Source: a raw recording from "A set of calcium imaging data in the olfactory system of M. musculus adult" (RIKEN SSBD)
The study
In vivo two-photon GCaMP imaging of sensory neuron cell bodies, their axon terminals in glomeruli, and mitral/tufted cells in adult mice, comparing activity during nasal airflow (natural breathing, artificial sniffing or continuous flow) and during odors at several dilutions.

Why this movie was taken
It is one of many recordings, a narrow strip scanned fast (about 28 Hz) to follow single sniff cycles. The mouse is tracheotomized, with artificial sniffing at one cycle per 0.6 s (inferred). GCaMP3 reports calcium in mitral/tufted cells, probably dendrites in glomeruli (inferred). Octylamine 1:100 (inferred from a file label) is given for 12 s; onset near 55 s is inferred, not recorded. Both panels show the same 274 x 24 µm strip. Top: fluorescence, gray. Bottom: dF/F against the 48-53 s mean, blurred 4 µm: black no change, red +30%, yellow +80%, white +150% or more, blue -25%, cyan -50%. Frames are 0.095 s apart, each the mean of 3 scans, covering 48.0-75.9 s of 81 s. No motion or bleaching correction; no breathing trace.

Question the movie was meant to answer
Does calcium in this strip change around the odor period, and if so when, where and in what relation to the sniff cycle?

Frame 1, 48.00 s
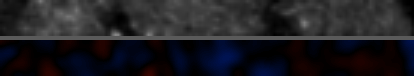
Mitral and tufted cells, the output neurons of the olfactory bulb, probably fill this strip with their apical dendritic tufts. In each glomerulus these tufts receive glutamate from sensory axons that share one odorant receptor, while periglomerular and short-axon cells restrain both the axon terminals and the tufts. Depolarization and spikes admit calcium, which GCaMP3 reports with a lag and a decay of several hundred milliseconds, so successive 0.6 s sniffs may partly merge. Airflow alone can drive some sensory neurons mechanically, so the tufts may follow the sniff before any odor arrives. Octylamine, an amine, should then test which glomeruli are excited, suppressed or shifted in timing.

For now the tufts appear to be at rest. GCaMP3 signal is modest and finely textured across three broad territories, separated by two dark gaps that are probably blood vessels or unlabelled tissue between glomeruli; the few brighter spots may be thick dendrites or small cell bodies. Calcium departs only weakly from its baseline mean, with slight rises and dips scattered through all three territories, and a broader dip in the middle one. These are as likely to be photon noise as activity, and a single frame cannot reveal sniff coupling.

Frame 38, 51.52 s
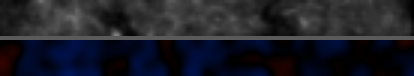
The tufts of the first and middle glomeruli follow the sniff before any odor arrives, most simply because airflow alone drives some of their sensory axons. Their GCaMP3 signal swings about 3% either side of its mean every 0.6 s, in step with one another, with neither a net rise nor a downward drift. The third territory shows almost none of this rhythm (about 0.5%), so the drive belongs to particular glomeruli rather than to the whole field.

Other work finds airflow-evoked input in roughly half of glomeruli, varying from one to the next, as expected if mechanosensitivity depends on the receptor (PMC13116878). Inhaling clean air can also carry traces of ambient odor, so mechanical drive is probable rather than shown. Tissue movement is a weak alternative: the strip shifts by only about 0.1 µm with the rhythm, and the third territory, with equally fine structure, hardly changes. The middle dip at 48.00 s is therefore largely the low phase of a sniff cycle.

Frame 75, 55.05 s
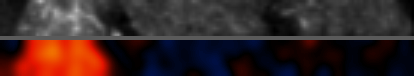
The first territory switches on as a unit, most simply because octylamine has reached sensory neurons whose receptor binds it. Its GCaMP3 signal is still at baseline at 54.95 s and roughly 40% above it by 55.05 s, a step much faster and larger than its pre-odor swing of about 3% per sniff. Fine branching processes brighten together, and the response stops at the dark gap, as expected if the dendritic tufts of one glomerulus share the same axonal input. Other work shows that external tufted cells and electrical coupling between sister dendrites amplify and synchronise such input; they probably contribute here. Tissue movement is an unlikely cause, since the bright spot in the gap and the neighbouring territories keep their position and brightness.

The middle territory swings with the sniffs until about 54.2 s, then shows only a weak peak and sits 2-4% low. That is too small and brief to call inhibition. The third territory stays at baseline, still without a clear rhythm. Since odor onset is inferred, latency cannot be measured.

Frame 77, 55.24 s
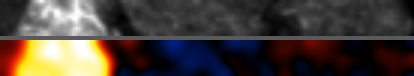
The first territory's tufts are still being driven hard. Their GCaMP3 signal climbs from roughly 40% above baseline to about 90% within 0.1 s, and then to about 125%, with the best-responding branches above 140%. The second step is smaller, but no peak is visible yet. Everything since the last baseline sample takes about 0.3 s, half a sniff cycle, so a single inhalation's burst of receptor input could produce it. Sustained spiking, backpropagating into the tufts, probably keeps admitting calcium, while indicator lag stretches the rise.

The same branches brighten in place, which strengthens the single-glomerulus reading. One lower flank rises at the same moments but only to about 100%, so its signal is smaller rather than later; weaker input to those dendrites is possible, but so is a brighter resting background diluting dF/F.

The middle territory remains slightly below baseline and the third only flickers, so excitation has not visibly spread to either. Inhibition there cannot be excluded, because GCaMP3 reports it poorly in quiet cells.

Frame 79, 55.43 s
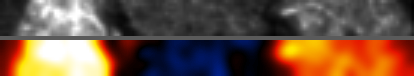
A second glomerulus now joins the response: the third territory's tufts, near baseline at 55.24 s, rise to roughly 20-25% above it within 0.1 s, then to about 40-75%. Calcium is highest in a short process bordering the gap, but fine branches throughout brighten in place, so sister dendrites probably share the drive. The first territory reaches its first peak, about 135%, at 55.33 s.

The third responds 0.3-0.4 s after the first, less than one sniff, and three sister recordings of this field give the same interval, so it is a stable property of these glomeruli. Weaker receptor binding, slower axonal input or early periglomerular inhibition could set it. An airflow-driven peak is unlikely, because this territory barely followed the sniffs before the odor.

The middle territory sinks to about 5% below baseline just when its next airflow-driven peak would be due. Excitation therefore did not spread through it, and either inhibition from its active neighbours or a loss of its own input now becomes a good explanation.

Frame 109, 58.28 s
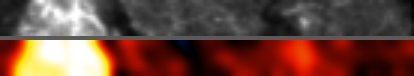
The two glomeruli now part ways: the first territory keeps firing strongly, while the third answers transiently. The first averages about 120-130% above baseline and swings some 15% either side of that once per 0.6 s sniff, so each inhalation renews octylamine-driven input and calcium only partly clears between sniffs.

The third territory's tufts peak near 130% at 55.7-55.9 s, then decline despite the neighbour's sustained drive. Its far flank halves about every 0.6 s, so input there has stopped or become weak; the branches beside the gap fade nearly twice as slowly and remain about 35% up at 58.28 s. Receptor adaptation, transmitter depression or periglomerular inhibition could end the response. The uneven decay suggests that the sister dendrites differ, or that two glomeruli abut here, qualifying my shared-drive reading.

The middle territory dips about 6% below baseline at 55.6 s and shows no sniff peaks, then crosses baseline near 56.4 s and creeps up to about 10%. The same brief dip follows odor arrival in three sister recordings, so suppression is likely. It need not act on the tufts themselves: suppressed calcium in mitral and tufted cells is usually accompanied by reduced glutamate input (PMC8059884).

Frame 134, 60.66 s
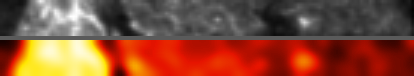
The middle glomerulus is being recruited gradually, several seconds behind the first. Averaged over a sniff, its tufts rise from about 10% above baseline at 58.4 s to 15% at 59.6 s, 27% at 60.2 s and just over 30% by 60.66 s. The largest step, at about 60.2 s, fits within one sniff and spans the whole territory; from then on a sniff-timed ripple reappears in its signal. The flank facing the first territory is the highest, about 40%. The rise stops at the gaps and leaves the third territory's far flank at 6-16%, which speaks against field-wide focus drift, and three sister recordings show the same slow recruitment.

Weak receptor input that builds with each inhalation could do this; in other glomeruli repeated inhalations are known to recruit glutamate release progressively (PMC8059884). Waning periglomerular inhibition is the main alternative.

The first territory settles slightly lower, averaging about 110% and still swinging by about 17% either way with each sniff, which implies continued drive with mild adaptation. A compact bright spot just inside the third territory, perhaps a thick dendrite or small cell body, rises and eases alongside the middle glomerulus (40 to 62 to about 50%), while the short process bordering the gap stays near 25%.

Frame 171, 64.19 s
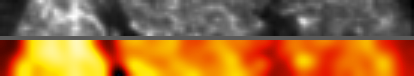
The middle and third glomeruli now build up together, sniff by sniff. Averaged over a sniff, the middle one rises from about 30% above baseline to 45% at 62.0 s, 57% at 62.6 s and nearly 70% by 63.8 s; the third territory's far flank goes from about 16% to 55% over the same period, and the compact spot near the gap strengthens too. The first glomerulus stays level at about 100%.

All three now pulse at the sniff rate, but not in unison. The middle glomerulus peaks about 0.1 s after the first and the third about 0.2 s after it, and the timing is nearly uniform inside each territory and changes at the gaps. Movement of the tissue would not give each glomerulus its own phase, so these pulses are rhythmic calcium entry, probably set by receptor-specific input timing and local inhibition.

The third territory's response is therefore biphasic rather than simply transient, so lasting receptor adaptation alone cannot explain its earlier decline. Its parallel rise with the middle territory suggests a common cause, probably odor building up in the mucosa or waning periglomerular and short-axon-cell inhibition. The same build-up recurs in three sister recordings, which makes a chance focus shift unlikely.

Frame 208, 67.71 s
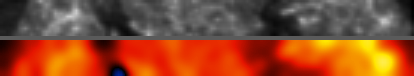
The three glomeruli lose their drive almost together, most simply because octylamine is switched off at the nose. Until then the third territory's far flank kept building, from sniff peaks near 60% to nearly 110% at 66.94 s, and the middle glomerulus averaged about 75% with peaks near 90% around 65 s. The first averaged about 95%, and its last sniff peak comes at 66.66 s. Its GCaMP3 signal then falls to 36% at 67.61 s without an intervening peak; the middle drops from 84% to about 32%, and the third's far flank from 109% to 51%, both within half a second. The falls begin in the usual order of their sniff peaks, first, middle, third, so they probably reflect one shared event.

That event comes about 12 s after the first glomerulus switched on, and three sister recordings fall at the same interval, which ties it to the end of the stimulus. The middle and third still show a small sniff-timed bump near 67.5 s, so airflow has not stopped; the first glomerulus alone misses a sniff. Loss of its receptor input, perhaps with inhibition following odor offset, could explain that. Branches keep their position to within about 0.2 µm, so tissue movement does not account for the fall.

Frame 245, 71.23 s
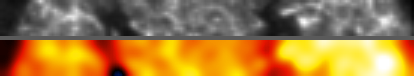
All three glomeruli become active again within a sniff or so of the sharp fall, although the odor should be off. The first territory's tufts jump from about 40% above baseline to 90% at 67.99 s, then average about 75%, below their odor-period level. The third bottoms near 45% at 67.99 s and climbs to an average of about 100% by 70.3 s, with peaks near 115% at its far flank, now the most active part of the strip. The middle starts lowest, about 25% at 67.90 s, and builds over several sniffs to average about 50%.

Renewed input, rather than slow calcium clearance, is needed to explain these rises. The same dip and recovery follow in three sister recordings, each locked to the end of the 12 s stimulus, so they are a reproducible response rather than a chance shift of the tissue. Octylamine probably lingers in the mucosa or the delivery line; continued firing of the bulb circuit after the odor is another possibility.

The sniff rhythm persists, but the relative timing has changed. The middle glomerulus now peaks about 0.23 s after the first and the third about 0.3 s after it, half a cycle, so the first and third nearly alternate.

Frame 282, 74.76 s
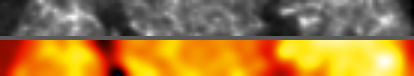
All three glomeruli hold a raised level about 8 s after the odor should have ended, each pulsing steadily with the sniff. Averaged over a sniff, GCaMP3 signal is about 73% above baseline in the first territory, 54% in the middle and nearly 100% in the third's far flank. Around those means the first swings about 8% either way, the middle 12% and the third about 15%, at 0.6 s per cycle. Calcium from an ended burst would have largely cleared within a few seconds, so rhythmic input must be renewing it, probably from lingering octylamine, or from circuits left more responsive to airflow.

The sniff swings are several times larger than before the odor in the first and middle glomeruli, and the third, which barely followed the sniff then, now follows it most strongly. The first glomerulus peaks about half a cycle away from the third, with the middle in between. One movement of the tissue could not easily produce such glomerulus-specific timing, and three sister recordings end in the same pattern. A focus contribution to the mean level cannot be excluded without a static marker.

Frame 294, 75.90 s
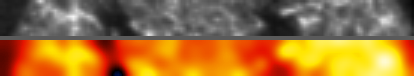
The glomeruli are still locked to the sniff as the recording shown ends, with the first out of step with its neighbours. The middle glomerulus falls from about 64% above baseline to 35% at 75.14 s, recovers to 63% by 75.42 s, and dips again at 75.71 s; the third's far flank swings between about 80 and 115% almost in step with it. The first glomerulus moves less, between about 57 and 72%, and peaks at 75.14 and 75.71 s, just when the middle is at its lowest. The two troughs are 0.57 s apart, one sampling step short of the sniff period.

Rhythmic receptor input, with inhibition between bursts, would give each glomerulus a preferred phase of this kind, so their relative timing as well as their level carries information about the stimulus. The fine structure of the middle territory looks softer at its troughs, as it would if the active dendrites simply lost contrast against background. Movement is a poor explanation, because it would have to dim two territories while brightening the third at each cycle, with displacements of only about 0.1 µm. None of the glomeruli returns to its pre-odor state.

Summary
Mitral and tufted cell dendrites, probably tufts in three neighbouring glomeruli, receive receptor-specific axonal input shaped by local inhibition; GCaMP3 reports the resulting calcium with a lag. Before the odor the first and middle glomeruli already follow the sniff weakly, about 3% either side of baseline and in step, while the third barely does. The first switches on at 55.05 s, peaks near 135% at 55.33 s, and then averages 95-130%, pulsing with every sniff. The third follows 0.3-0.4 s later, peaks near 130% at 55.7-55.9 s, fades, then builds again to nearly 110% at 66.94 s. The middle dips about 6% at 55.6 s, then ramps up to peaks near 90% around 65 s. All three fall sharply from about 66.7-67 s, 12 s after onset, then recover within a sniff or so to a raised, sniff-locked state that lasts to 75.90 s. Three sister recordings of the same field show the same sequence.

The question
Yes, for this strip. Calcium changes at odor onset and again at the inferred offset near 67 s, and the place and order are clear: 48.00 s shows rest, 55.24 s the first glomerulus alone, 60.66 s the middle one joining, and 67.71 s the fall. Calcium is locked to a rhythm of 0.6 s per cycle, the inferred sniff, in all three once they are active. During the odor the middle peaks about 0.1 s and the third about 0.2 s after the first; afterwards these lags widen to about 0.25 s and half a cycle. Timing is uniform within each glomerulus and changes at its border, with only about 0.1 µm of rhythmic displacement, so movement is an unlikely cause. Absolute phase and true latency still need a breathing and valve trace, and without a blank the odor itself is not proven to be the cause. The percentages are probably underestimates, because the detector offset was not subtracted.

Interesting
1. The middle glomerulus dips at odor onset, loses its airflow rhythm, and then takes seconds to be recruited. Inhibition from its neighbours, or suppressed receptor input followed by slow build-up, could explain this. I am confident of the sequence, which repeats in four trials, and unsure of the cause. Repeated dilutions, simultaneous axon-terminal imaging and local GABA receptor block would test it.

2. Each glomerulus has its own sniff phase, and the phases spread apart over the trial: in step with airflow alone, staggered during odor, and nearly alternating between the first and third afterwards. I am confident of the relative timing; whether receptor input or bulb inhibition sets it is open. Imaging sensory axon terminals in the same glomeruli, with a breathing trace, would separate them.

3. After a sharp dip about 12.5 s after onset, during which the first glomerulus misses a sniff, all three resume, and the third becomes more active than during most of the odor. Lingering octylamine or prolonged circuit activity are both possible. I am confident that the response is reproducible and unsure of the cause. A photoionization detector at the nose, a valve trace and a blank trial would decide.

